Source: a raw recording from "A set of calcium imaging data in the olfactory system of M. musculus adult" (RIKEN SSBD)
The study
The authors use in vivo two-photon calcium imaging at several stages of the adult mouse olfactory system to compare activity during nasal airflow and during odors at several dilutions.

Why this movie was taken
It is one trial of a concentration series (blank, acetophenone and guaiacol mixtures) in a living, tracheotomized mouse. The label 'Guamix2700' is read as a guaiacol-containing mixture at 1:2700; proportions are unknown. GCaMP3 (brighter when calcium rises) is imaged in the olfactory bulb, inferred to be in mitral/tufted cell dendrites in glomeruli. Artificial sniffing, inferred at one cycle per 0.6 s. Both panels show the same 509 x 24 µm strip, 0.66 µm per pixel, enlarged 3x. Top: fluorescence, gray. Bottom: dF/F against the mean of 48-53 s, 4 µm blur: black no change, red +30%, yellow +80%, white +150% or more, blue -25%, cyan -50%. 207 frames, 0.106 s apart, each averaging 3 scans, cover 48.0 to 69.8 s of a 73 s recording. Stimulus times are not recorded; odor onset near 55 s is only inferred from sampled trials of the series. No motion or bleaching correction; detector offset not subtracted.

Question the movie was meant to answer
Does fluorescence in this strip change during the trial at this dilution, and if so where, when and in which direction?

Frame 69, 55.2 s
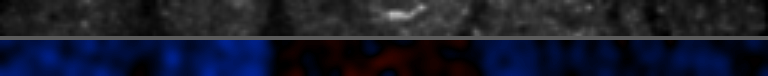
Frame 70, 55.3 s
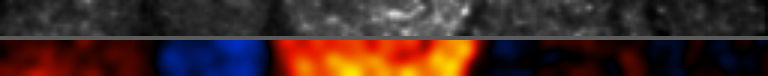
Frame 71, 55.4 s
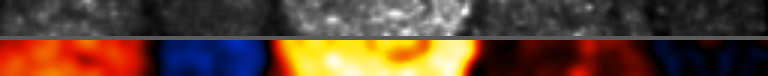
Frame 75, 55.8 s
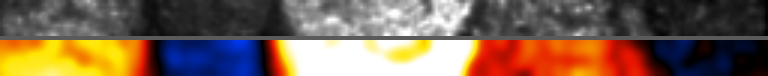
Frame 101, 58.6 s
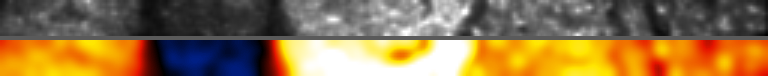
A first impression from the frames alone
One glomerulus is lowered and loses its airflow rhythm, starting at the very sniff in which its neighbours switch on. Seen: from an ordinary trough near -9% at 55.2 s, the adjacent tuft goes to about -11% and then -12% instead of rebounding, as the middle and near-end tufts rise. It deepens to about -15% when they surge again, and its rhythm shrinks to about a third. The dark gaps beside it do not fall with it. Established: periglomerular and short-axon cells can inhibit mitral/tufted dendrites of other glomeruli. Inference: removal of ongoing airflow-driven activity, either by lateral inhibition or by odor reducing this glomerulus's own sensory input. The unsubtracted detector offset means the true fractional fall may be larger.

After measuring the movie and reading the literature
Odor dims one bulb unit and its rhythm
In 3 of 4 smell trials in one mouse, and not in the one no-smell trial, one round unit of the olfactory bulb stayed dimmer and pulsed only about a third to a half as strongly with the airflow while the other four measured units brightened, an example of a known kind of odor suppression whose cause is untested.

The tests that would name a cause (sensory-axon imaging of this glomerulus, receptor blockers, stopping the airflow) cannot be run on these files. What follows concerns one glomerulus in one mouse, with one trial per condition.

Before odor, the adjacent tuft pulses with the 0.6 s sniff. At odor onset it goes through an ordinary trough, misses the next upstroke, and stays lowered at -0.110 on average while the other four measured tufts brighten. Its one-cycle means and its 3-cycle rhythm amplitudes during odor do not overlap those before. Its rhythm falls to 31%, so 'loses' is too strong: it is reduced.

The lasting fall occurs in 3 of 4 odor trials, with rhythm at 31-44% of its pre-odor value, and not in the 1 blank. The exception is the strongest acetophenone mixture, where the fall lasts about 1.5 s and gives way to excitation up to +0.30 with a larger rhythm. Dose and time therefore decide the sign. After odor the tuft rides above baseline in 3 of 4 trials and dips again in the fourth.

Imaging faults do not explain it. The gaps brighten, the texture keeps its pattern, and the whole core dims together. Averaging three scans leaves nearly six samples per sniff, and the blur could only import light from brighter neighbors. The excerpt begins at 48 s, so earlier history is unseen.

Two measurements narrow the first reader's claim. The far tuft also misses its first upstroke in 4 of 4 odor trials before brightening, so the coincidence at the very first sniff is shared; broad early inhibition or a one-sniff airflow disturbance could contribute. And the near-end tuft nearly loses its rhythm after odor in 4 of 4 trials, at a slightly lowered level. Rhythm loss is therefore no signature of lateral inhibition. What remains particular to the adjacent tuft is suppression sustained through the odor.

Cause is open between reduced sensory drive and inhibition within the bulb, about even. Against the middle tuft as sole inhibitor, in 1 of 4 odor trials it was re-excited after odor while the adjacent tuft pulsed fully. Its responses at different doses cannot be compared, because they are clipped. In favor of reduced drive, suppressed tufts nearly always lost glutamate in another study (PMC8059884).

The nearest paper opened, PMC11908152, already reports suppressed M/T glomeruli and ones that switch from suppression to excitation with concentration. Only the reduced airflow rhythm goes beyond the passages I read. The probable source paper was not available and may plot it.

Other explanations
1. Inhibition from other glomeruli (about 45%, within the total for bulb inhibition). For: the fall comes within 0-1 frame of the middle tuft's rise in 4 of 4 odor trials; the far tuft also misses its first upstroke in 4 of 4, as broad early inhibition would predict. Against: the post-odor dissociation in 1 of 4 trials.

2. Reduced sensory input, by receptor or terminal inhibition (about 45%). For: PMC8059884. Against: no direct measurement here, and the far tuft's early missed upstroke is not specially predicted.

3. Airflow disturbance at odor onset (lasting change under 3%; contribution to the first missed upstroke about 10%). Against: the other four tufts keep a stronger rhythm through the odor, and the blank loses nothing. Not settled: that the valve switched in the blank is assumed, and a one-sniff disturbance could explain the far tuft's missed upstroke.

4. Motion, focus or bleaching (under 2%). Against: reversible, texture 0.95, gaps rise.

5. Hemodynamics (under 3%). Against: it begins and ends within about a sniff in the main movie, and removes a 0.6 s rhythm. No second color channel exists to test it.

6. Display, blur or averaging (under 2%). Averaging 3 scans leaves 5.6 samples per sniff and cannot erase the rhythm in one tuft alone. The blur can only carry a neighbor's light inwards, which would raise this tuft. The gray panel agrees in sign.

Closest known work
Nearest: PMC11908152 (opened, passages read). M/T glomeruli over a concentration range in awake mice: 125 suppressed with rising concentration, 92 switching from suppressed at low to excited at high. Same: suppressed beside excited glomeruli, and a low/high switch like our acetophenone pair (1 glomerulus, 1 trial per dose). Different: awake, no artificial sniffing.

PMC8059884 (opened, passages read). Suppressed M/T calcium nearly always accompanied by reduced glutamate; biphasic responses reported. Different: measures input, which this movie cannot.

PMC6597857 (opened, passages read). Odor-evoked M/T suppression with artificial inhalation, rare there. Different: response to a single inhalation.

PMC7335155 (opened, passages read). Odor antagonism and inhibitory responses in sensory neurons; cites Inagaki et al. 2020, not found openly.

PMC13116878 (opened, passages read). Airflow sustains basal glomerular activity.

PMC6367436 (abstract only). Strong lateral inhibition is scarce.

Left as new: only the selective shrinking of the airflow rhythm in one glomerulus, not found in the passages read, and perhaps in the unread source paper.

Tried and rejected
- Residual rhythm as bleed-through: rejected by phase in the main movie (-46 deg against -134 and -125) and in Gua 1:900 and Acp 1:8100, where it stays near the tuft's own pre-odor phase.
- Motion, focus: rejected. Whole-field dimming: rejected, gaps rise.
- Sustained airflow loss: rejected by the other tufts' rhythm.
- Comparing the middle tuft's strength across acetophenone doses as evidence against lateral inhibition: withdrawn, because 45-59% of its pixels are clipped.
- A general 'rebound above baseline': withdrawn. It holds in 3 of 4 odor trials; in Acp 1:300 the tuft dips again to about -0.16 after odor.
- Rhythm loss or missed first upstroke as unique to this tuft: withdrawn.
- Exact fractional fall and timing finer than one sniff: not recoverable.
- Middle tuft as sole inhibitor: weakened by 1 of 4 trials, not excluded.

